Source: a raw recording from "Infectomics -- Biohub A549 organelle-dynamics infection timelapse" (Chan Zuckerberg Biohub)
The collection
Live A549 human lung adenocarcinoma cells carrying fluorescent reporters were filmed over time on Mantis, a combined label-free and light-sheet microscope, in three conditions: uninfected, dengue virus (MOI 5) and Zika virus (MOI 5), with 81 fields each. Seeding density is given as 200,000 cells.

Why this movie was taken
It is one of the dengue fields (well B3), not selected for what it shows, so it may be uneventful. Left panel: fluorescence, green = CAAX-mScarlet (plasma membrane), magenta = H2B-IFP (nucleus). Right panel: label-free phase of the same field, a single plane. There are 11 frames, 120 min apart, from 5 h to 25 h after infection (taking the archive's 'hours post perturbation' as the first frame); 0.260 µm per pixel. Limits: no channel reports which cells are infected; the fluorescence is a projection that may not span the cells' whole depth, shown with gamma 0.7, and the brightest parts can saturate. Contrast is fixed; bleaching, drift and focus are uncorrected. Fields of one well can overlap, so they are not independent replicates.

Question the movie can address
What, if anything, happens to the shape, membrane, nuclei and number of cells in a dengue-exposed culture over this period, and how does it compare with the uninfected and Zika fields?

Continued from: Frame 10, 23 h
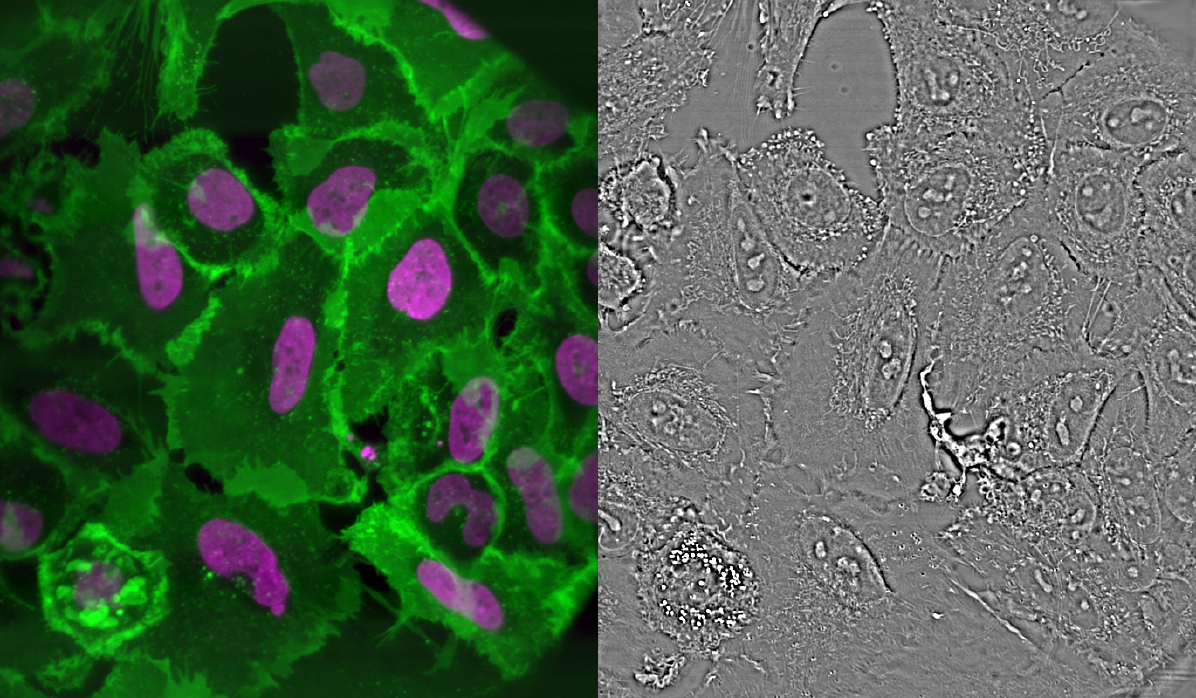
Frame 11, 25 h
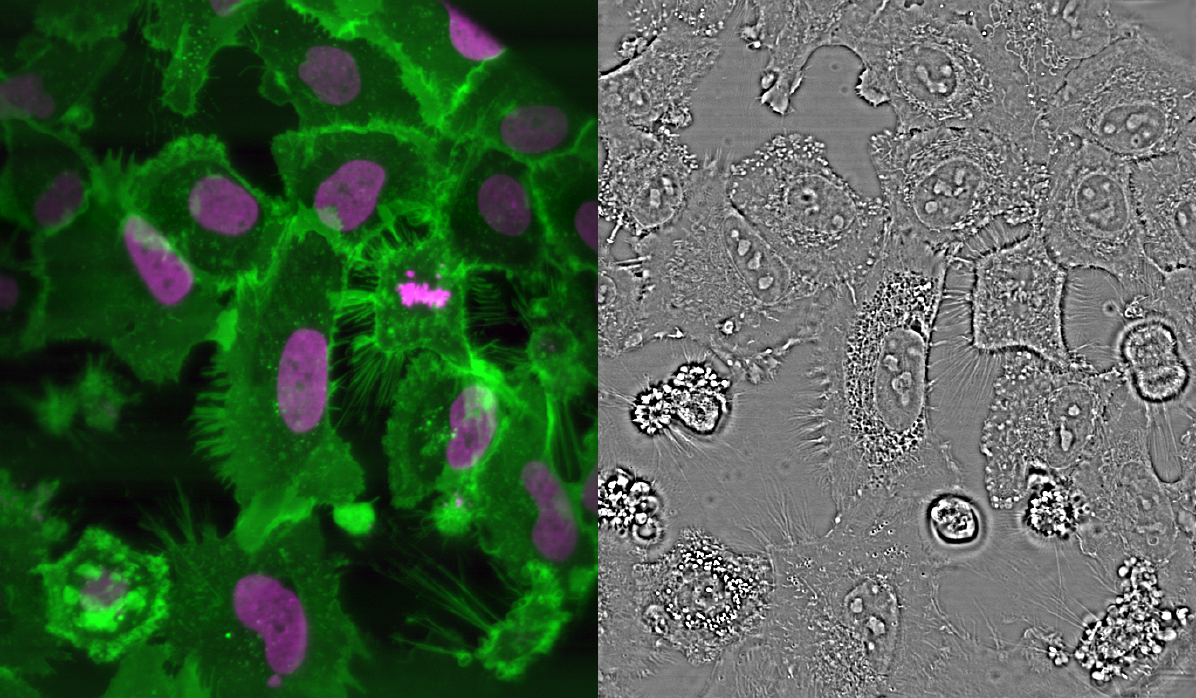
Death has spread from one cell to several within two hours. Three flat cells that still had smooth nuclei at 23 h, at the lower left, lower right and left edge, have collapsed into blebbed, refractile bodies, some still tethered by CAAX-rich fibres. The C-shaped nucleus has gone, with H2B fragments and rounded remains nearby, so the second daughter probably died too. Blebbing fits apoptosis. Dengue could be the cause, but A549 cells infected at the same MOI looked like mock cells at 28 h in other work (PMC3966871), so death this early is not simply expected; phototoxicity or other stress could also do this.

The left central cell has narrowed, leaving a comb of retraction fibres, and dense vesicles or vacuoles crowd its intact nucleus, probably from stress.

Others still divide. The bright-H2B cell beside it is in metaphase, with a few chromosomes off the plate, and a rounded right-edge cell is pinched by a smooth furrow, probably cytokinesis. The left-edge pair has respread, confirming its division. The probable micronucleus remains at the large nucleus's tip, and the granular cell has outlasted several neighbours.

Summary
A549 cells crawl, adhere and divide into a patchy sheet. CAAX-mScarlet traces their margins and contacts, and H2B-IFP their chromatin. From 5 to 13 h they migrated, ruffled and closed gaps, turning ragged overlaps into continuous seams. Rounding at 9 h, one cell with chromosome-like specks, and paired nuclei at 11 h suggest divisions between frames. At 15 h one cell was in anaphase, and by 17 h it had two daughters with misshapen nuclei. The sheet stayed largely intact to 21 h, with about 23 visible nuclei against about 16 at 5 h, a rough count because cells cross the edges. At 23 h one daughter had probably died by apoptosis while a left-edge cell was dividing. By 25 h three flat cells and probably the other daughter had become refractile remains, and about 18 interphase nuclei remained. Cell-free area fell from about 27% to 7% by 23 h, then rose to 16%. One cell was in metaphase and another was apparently in cytokinesis, so death and proliferation coexisted.

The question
It is answered partly. In this field cells spread, moved and divided until 21 h, then about five of some two dozen died by 25 h. Two other fields of the same dengue well lost about two or three cells each at 19-25 h, with little or modest gap reopening, so this field is the worst of three. Two uninfected fields went on filling their gaps to 25 h without clear blebbing death after 19 h, although one had a blebbed clump at 17 h. One Zika field had blebbed bodies from about 13 h and several at 23-25 h, but its gaps did not reopen. Late death is therefore more frequent in these infected fields, but one well per condition and few fields cannot establish an effect. Infection is unmarked, and A549 cells at the same MOI showed no obvious morphological change at 28 h in other work (PMC3966871), so no death can be assigned to virus.

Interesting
1. The daughters of the 15 h anaphase had misshapen nuclei and both probably died by 25 h, while a nearby metaphase cell had chromosomes off its plate. Mitotic errors may lead to death, but lobed nuclei also occur in uninfected fields, three cells with smooth nuclei died too, and the plate may still have been aligning. Confidence is low. Image every few minutes, track lineages in all conditions, and stain viral antigen afterwards.

2. At 25 h the left central cell had dense vesicles or vacuoles around an intact nucleus. In other work Zika causes vacuolation with ER development in human myoblasts (PMC7508361), so this could be virus-induced ER swelling, but lysosomes or lipid droplets could look similar. The change is clear; its cause is a guess. Test with ER, lysosome and lipid dyes plus NS3 or dsRNA staining.

3. The granular cell kept its granules and CAAX-rich clumps for 20 hours while its H2B signal fell about fivefold, far more than in two other cells measured, from chromatin loss or a nucleus leaving the imaged depth. It may be storing lipid or undegraded material, or be senescent. Its persistence is certain; its identity is not. Stain lipids, LAMP1 and senescence markers, and check uninfected wells.

